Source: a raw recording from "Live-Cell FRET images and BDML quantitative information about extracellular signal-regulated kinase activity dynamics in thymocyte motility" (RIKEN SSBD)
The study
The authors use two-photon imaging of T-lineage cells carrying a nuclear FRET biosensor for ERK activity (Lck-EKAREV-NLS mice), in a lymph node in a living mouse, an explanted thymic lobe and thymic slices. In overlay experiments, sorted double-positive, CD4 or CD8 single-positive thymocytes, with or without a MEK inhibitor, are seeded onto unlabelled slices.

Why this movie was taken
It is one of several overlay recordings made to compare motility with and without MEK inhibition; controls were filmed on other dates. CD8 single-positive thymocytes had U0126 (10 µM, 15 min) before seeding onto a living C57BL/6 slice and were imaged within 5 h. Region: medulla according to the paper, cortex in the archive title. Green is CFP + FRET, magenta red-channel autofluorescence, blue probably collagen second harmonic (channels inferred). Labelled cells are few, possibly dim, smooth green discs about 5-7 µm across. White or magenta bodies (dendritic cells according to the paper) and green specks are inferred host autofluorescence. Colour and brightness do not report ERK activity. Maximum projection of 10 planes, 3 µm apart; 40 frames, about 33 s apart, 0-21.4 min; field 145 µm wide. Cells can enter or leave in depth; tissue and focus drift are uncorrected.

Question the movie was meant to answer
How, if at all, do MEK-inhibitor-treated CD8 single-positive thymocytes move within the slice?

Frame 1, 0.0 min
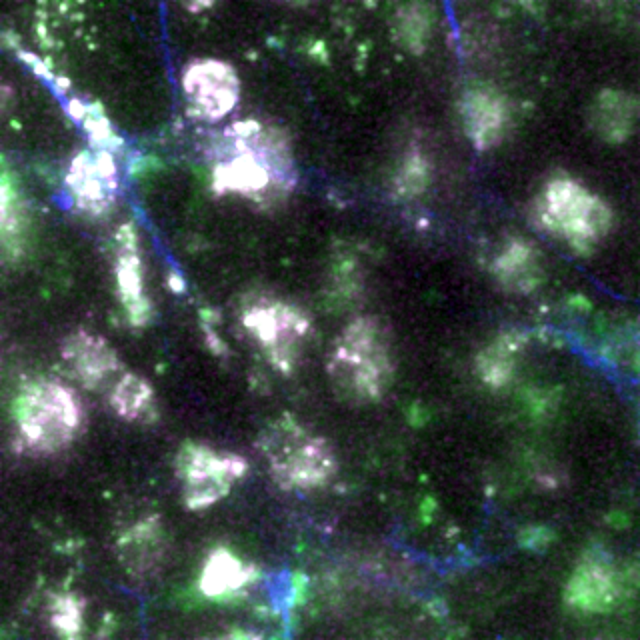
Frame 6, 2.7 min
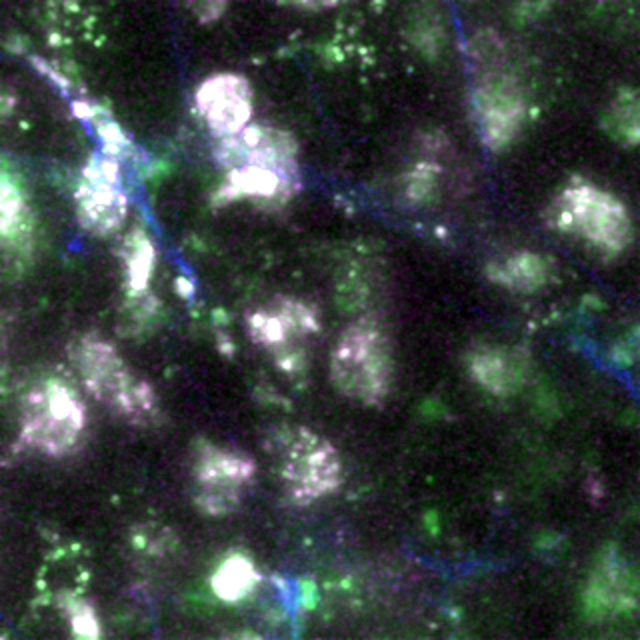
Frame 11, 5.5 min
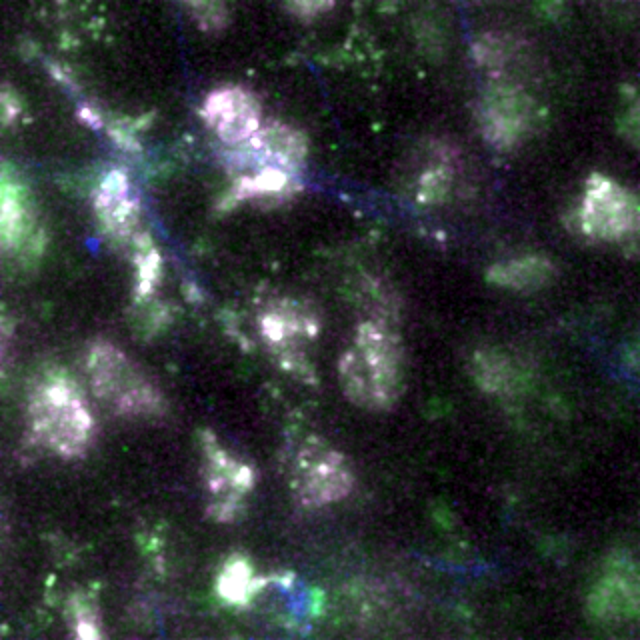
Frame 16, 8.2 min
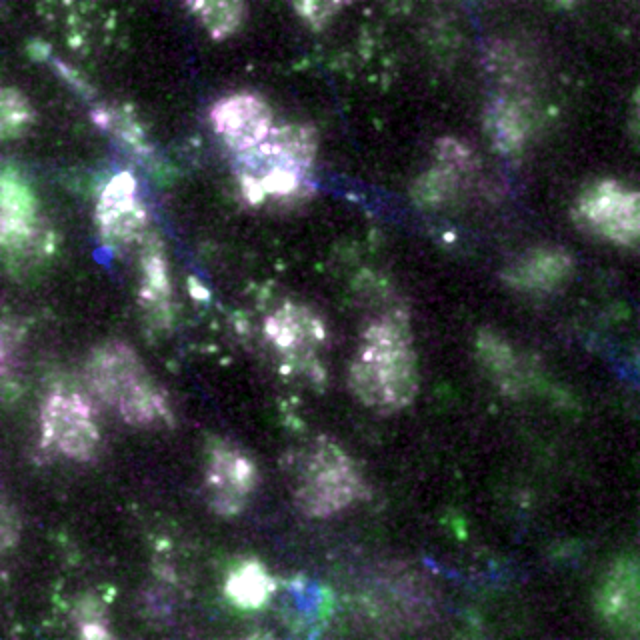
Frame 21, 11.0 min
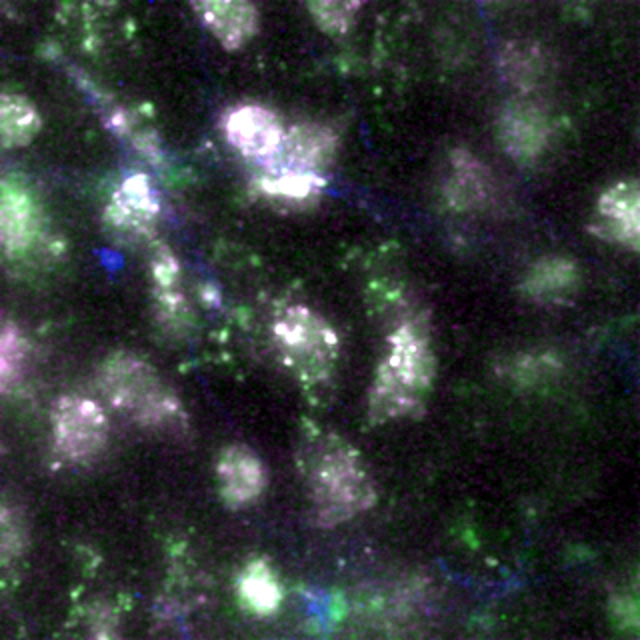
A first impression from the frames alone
A body with presumed second-harmonic signal leaves a host cell's flank in two separate moves. Seen: the body starts against the granular host cell. It moves about 8-9 µm by 1.6 min, mostly follows tissue drift until about 11 min, then moves roughly 8 µm again by 13.2 min and ends several µm clear of the cell. It looks larger and rounder when isolated, and neighbouring host cells do not make these moves. Established knowledge: anchored collagen should not travel separately, while vitamin A droplets, crystals and some other materials can also emit in a short-wavelength channel. Inference: it could be a motile host cell with its own blue emission, for instance a lipid- or retinoid-loaded cell, or a fragment released or pushed by the phagocyte. Its second move overlaps the compaction of the neighbouring host cell, which hints at a mechanical link. An oblique fibre crossing the imaged depth remains possible.

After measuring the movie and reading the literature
A blue-only body moves through thymus slice
In one movie of a mouse thymus slice, one small body visible only in the blue detector shifted about 20 micrometres past its surroundings in stop-and-go steps, which is unlike the fixed collagen strands nearby, but what it is and what moved it are unknown.

The tests that would identify this body cannot be run here: raw z-planes, a change of wavelength or polarisation, and stains. What follows is one body in one movie.

Most blue signal in the slice lies in strands that drift with the tissue and are presumed to be collagen second harmonic. One compact blue-only body does not. It starts overlapping a granular host cell beside a strand and ends well clear of it. Measured against nine host landmarks, it ends 19.5 um away: 10 um forward in 2.2 min, almost 4 um back, 3 um of slow creep, almost 8 um forward in 2.2 min, then parked for 8 min. None of the nine landmarks moved as far in either fast stretch, although the landmarks themselves are not rigid and one fading cell ends 11 um off in the opposite direction. An unseeded search found the same blob in 40 of 40 frames. The reader's two moves are therefore confirmed; the reversal and creep are additions.

One of my own arguments failed on checking. I first found the body flickering much more than bright host cells. Against spots of its own size its typical flicker is ordinary, 13% against 15% per frame; only a few deep dropouts, at frames 3, 5 and 33-35, stand out. Flicker therefore does not show a rotating crystal or fragment.

Could the projection have made it? Lateral drift and one general loss of focus could not. A long oblique strand should appear as a line in a 27 um projection, and none is left along the path. A strand tip at the edge of the stack, or a bright point shifting along a faint strand, remains possible. Clipped brightness and threshold also affect the apparent size.

What remains is a particle being carried or shifting loose, or a motile host cell with blue emission. The speeds suit a leukocyte, but no carrier is seen, and unlabelled thymocytes would be invisible. Expulsion by the compacting host cell is not supported: steps do not correlate at any threshold, though the outlines are imperfect.

The sister inhibitor movie has one blue body that stays near its place; both controls have too little blue signal to test. Nothing can be attributed to the inhibitor. The source paper, PMC6277225, does not mention such a body in the parts read. The nearest opened slice study, PMC3660248, uses second harmonic only for orientation. Starch and spindles can emit second harmonic, so ordinary sources stay open. The movement is solid; the identity is not.

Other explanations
1. Motile host cell with its own blue emission (about 35%). For: disc about 5-6 um across plus halo, stop-and-go and reversal at 3.5-4.7 um/min, ordinary typical flicker. Against: deep dropouts at frames 3, 5 and 33-35; no match in other channels.
2. Fibre tip, or a fibre's bright point, sliding with focus (about 12%). For: tissue drifts and only projections exist; raw planes, the reader's own refuting test, are unavailable. Against: a long oblique fibre should appear as a line in a 27 um projection; the body stays compact, reverses, then parks, and no line is left.
3. Different objects mistaken for one (about 8%). For: 33 s sampling, faint frames, occasional extra blobs. Against: one dominant blob in 40 of 40 frames.
4. Seeded thymocyte (included in none of the above; negligible): it would be green.
5. Mechanism, not identity - pushed out by compaction of the host cell: not supported. Long axis shortens, but step correlations are null at 3 of 3 thresholds (rho -0.26 to 0.08, p at least 0.11) and at the first outline. The lowest threshold merges the cell with its neighbour and the first outline was clipped; shortening also occurs partly before the second move.

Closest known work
Nearest opened: PMC3660248 (passages). Same: two-photon imaging of mouse thymic slices with cells seeded on top, and second harmonic used to find the capsule. Different: moving and dying cells are dye- or reporter-labelled; no mobile unlabelled blue body in the passages read. Left as new: one unexplained mobile blue-only body.
PMC6277225 (passages opened): source paper, same slices; labelled cells only.
PMC5382894 (passages opened): starch granules emit strong second harmonic; shows that a contaminant could, not that one did.
PMC5533768 (passages opened): microtubule arrays such as mitotic spindles can emit second harmonic; a possible cell-borne source, in zebrafish, untested here.
No paper on a moving second-harmonic body in thymus was found in ten searches of titles and abstracts; collagen uptake by macrophages and Ym1 crystals could not be searched specifically.

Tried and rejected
Withdrawn: my claim that the body flickers far more than host cells; same-size controls cancel the typical difference and leave only a few dropouts. Withdrawn: reading the controls as lacking such bodies; their blue channel is too weak. The first automatic tracker took the fibre at frame 1 and lost frames 32-33. Rejected as the whole cause: lateral tissue drift (median 12 um) and a general focus drop at the dropouts. A red or green carrier was not found, but that test cannot see an unlabelled thymocyte and so does not count as a negative. Host compaction link tested four ways, all null, all imperfect. Late searches refused by the limit.

